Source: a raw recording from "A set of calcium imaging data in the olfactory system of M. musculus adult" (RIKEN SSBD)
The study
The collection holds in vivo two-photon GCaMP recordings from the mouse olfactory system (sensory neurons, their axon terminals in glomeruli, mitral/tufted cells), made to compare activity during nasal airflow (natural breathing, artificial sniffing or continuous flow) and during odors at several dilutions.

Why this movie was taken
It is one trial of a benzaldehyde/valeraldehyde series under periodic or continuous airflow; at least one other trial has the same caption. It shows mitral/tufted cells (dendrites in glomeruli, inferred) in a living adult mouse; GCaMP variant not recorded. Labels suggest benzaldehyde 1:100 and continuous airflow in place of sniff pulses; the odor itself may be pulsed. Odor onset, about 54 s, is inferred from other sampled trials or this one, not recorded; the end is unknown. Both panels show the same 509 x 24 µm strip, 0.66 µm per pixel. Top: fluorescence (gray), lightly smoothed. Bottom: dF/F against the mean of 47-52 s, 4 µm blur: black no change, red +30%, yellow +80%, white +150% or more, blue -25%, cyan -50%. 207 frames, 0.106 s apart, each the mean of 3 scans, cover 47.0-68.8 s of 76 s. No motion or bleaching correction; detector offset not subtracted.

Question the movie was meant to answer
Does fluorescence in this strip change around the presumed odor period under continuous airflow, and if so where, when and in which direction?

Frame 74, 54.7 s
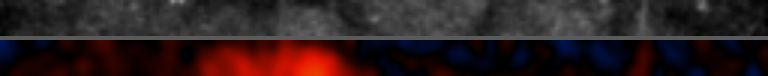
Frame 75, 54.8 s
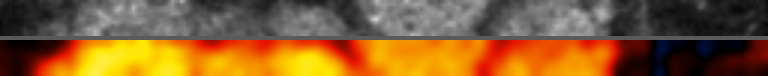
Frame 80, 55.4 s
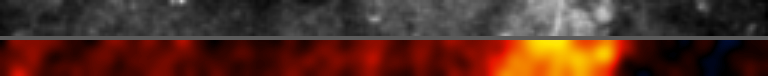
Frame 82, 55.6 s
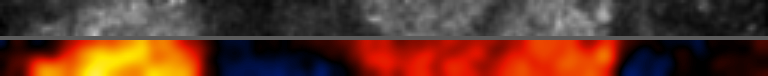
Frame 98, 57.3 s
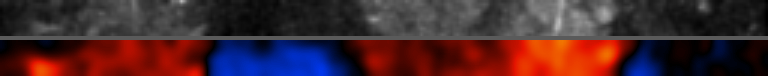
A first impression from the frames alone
The earliest responder fires once, then falls below rest and skips every later volley. Frames: this territory rises first (54.7 s), is the first to fade, is slightly low by 55.6 s, and reaches about -15% to -20% while neighbours on both sides fire nine more volleys. The excited and suppressed zones have nearly the same dome outline, so the sign change is probably in the same tufts. Knowledge: short latency often marks sensitive, strong input, strongly driven sensory neurons can stop spiking by adaptation or depolarization block, and local interneurons can suppress tufts. Inference: at this high concentration the most sensitive input may fire once and then go silent, removing even tonic drive. Recruited inhibition or an inhibitory odor effect at the receptor would look similar.

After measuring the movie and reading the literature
First-responding glomerulus fires once, then goes dim
In two of two trials with a strong almond-like odor, one patch of a mouse's smell centre reacted about a tenth of a second or less before its neighbours, gave one short burst, and then stayed dimmer than before the odor for about 13 seconds while neighbouring patches kept responding in repeated bursts.

The tests that would settle the cause could not be run: no weaker benzaldehyde, blank-air, sensory-terminal or drug recording was offered. What follows is a firm observation with an untested mechanism.

In 2 of 2 benzaldehyde 1:100 trials under continuous airflow, one dome-shaped territory of the same strip behaves unlike its neighbours. It rises first, by one frame in the main movie and only about a third of a frame, by interpolation, in trial 96. Its burst is short: 0.26-0.28 s at half height, against 0.38-0.48 s in three neighbours. It then falls below its pre-odor level. Neighbours fire nine further volleys; the territory shows no clear one. Its faint ripple fades inward from the edges and is smaller than the background's, as spilled light would be. The excited and suppressed maps match in outline. The suppression lasts about 7.7 s beyond the last volley, longer than the first reader's frame range, and lifts within about a second.

Blur, three-scan averaging and the narrow, clipped excerpt limit the timing of the lead and hide any later rebound, but they do not create a replicated, odor-specific dark zone visible in both panels. In 1 of 1 valeraldehyde trial under continuous air the same territory follows all ten volleys, and in 2 of 2 under periodic air it keeps cycling.

The best explanation, at about 60%, is that the sensory neurons feeding this glomerulus fire a burst and then fail to transmit, removing even their tonic drive. Its main support is the nearest known paper, PMC11633753. It describes a brief burst, a fall below baseline and delayed recovery in mitral/tufted glomeruli, and finds the adaptation in nerve terminals despite blockers of presynaptic inhibition.

Several measurements cut against this. The territory also leads with valeraldehyde, so being first does not show special sensitivity to benzaldehyde. Neighbours also undershoot after the odor, though they recover sooner. The published glomerulus lags at high concentration, whereas this one leads, and no rebound is seen before the clip ends. Bulb inhibition, favoured by a preprint for related losses (PMC11908152), remains the main rival; it fits poorly with suppression that stays flat while neighbours have stopped and recover, but a long-lasting inhibitory state is possible.

The likely source paper could not be read and may already plot these trials. What is left as new is modest: another odor, and silence that persists across nine neighbouring volleys and seconds of odor-free air.

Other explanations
1. Inhibition within the bulb, about 25%. For: active neighbours, general post-odor undershoot in A, C and D, and a preprint that attributes loss of response in sensitive glomeruli to it (PMC11908152). Against: T stays flat at -0.20 for 61.5-67.5 s while neighbours recover. A long-lasting inhibitory state is not excluded.
2. Receptor- or transduction-level adaptation without block, or inhibitory odor action after a brief excitation, about 12%. For: glomerulus- and odor-specific. Against: adaptation alone does not readily give a below-rest level; pure inhibition does not predict the burst. Not separable here.
3. Different dendrites or depths carrying the two phases, about 2%. Against: closely matching maps and almost no lateral shift. Axial mixing is untested.
4. Artefact, under 1%. Averaging three scans and interpolating limit the timing of the lead; 4 µm blur spreads neighbour light and explains the small ripple; the 24 µm strip and 47-68.8 s excerpt hide the rest of the glomerulus and any rebound. None of these makes a dark, odor-specific, replicated silence lasting about 13 s that is also seen in the less-blurred gray panel.
5. Depolarization block of the mitral/tufted cells themselves: disfavoured, because calcium would be expected to stay high (inference).

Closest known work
NEAREST, opened: PMC11633753 (Science Advances 2024). SAME: two-photon GCaMP of mitral/tufted glomeruli in mouse; at high concentration the most sensitive glomerulus gives a brief burst, falls below baseline, and recovers with rebound after the odor ends; attributed to sensory-neuron depolarization block with terminal imaging, drugs and a model. DIFFERS: ethyl tiglate and hexyl acetate, not benzaldehyde; no continuous artificial airflow with repeated volleys in the passages read; their glomerulus lags at high concentration, T leads. LEFT AS NEW: another odor, and silence persisting across nine volleys of neighbours under continuous air.
PMC7198493 (Nature Communications 2020; opened). SAME: burst then silence by sustained depolarization under repeated stimuli. DIFFERS: mainly OMP-knockout receptor neurons, electrical recordings.
PMC11908152 (bioRxiv preprint 2025; opened). SAME: sensitive mitral/tufted glomeruli lose response at high concentration. DIFFERS: attributed to bulb inhibition, and described as smaller responses rather than rapid adaptation.
PMC4585128 (abstract only): glomerular habituation with reduced peripheral input, 30 s odor.
PMC7335155 (abstract only): antagonism in sensory neurons with mixtures.

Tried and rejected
A piecewise color decode clipped values near +0.3; replaced by nearest-color lookup. T ripple as a true response: rejected as the main reading, since it decays inward from the edges and is smaller than the background ripple. T as two glomeruli: its halves correlate above 0.99 under periodic air, but A and D also reach about 0.96 with T, so unresolved. The half-decay listed for A in trial 96 in a check used a later volley's peak; corrected in a check. The width test stopped with an error in trial 100 at a territory without an onset; the T and A values had already printed. Absolute brightness between movies was not compared, because display contrast differs. Concentration dependence, blank air, terminals and rebound: no usable data.

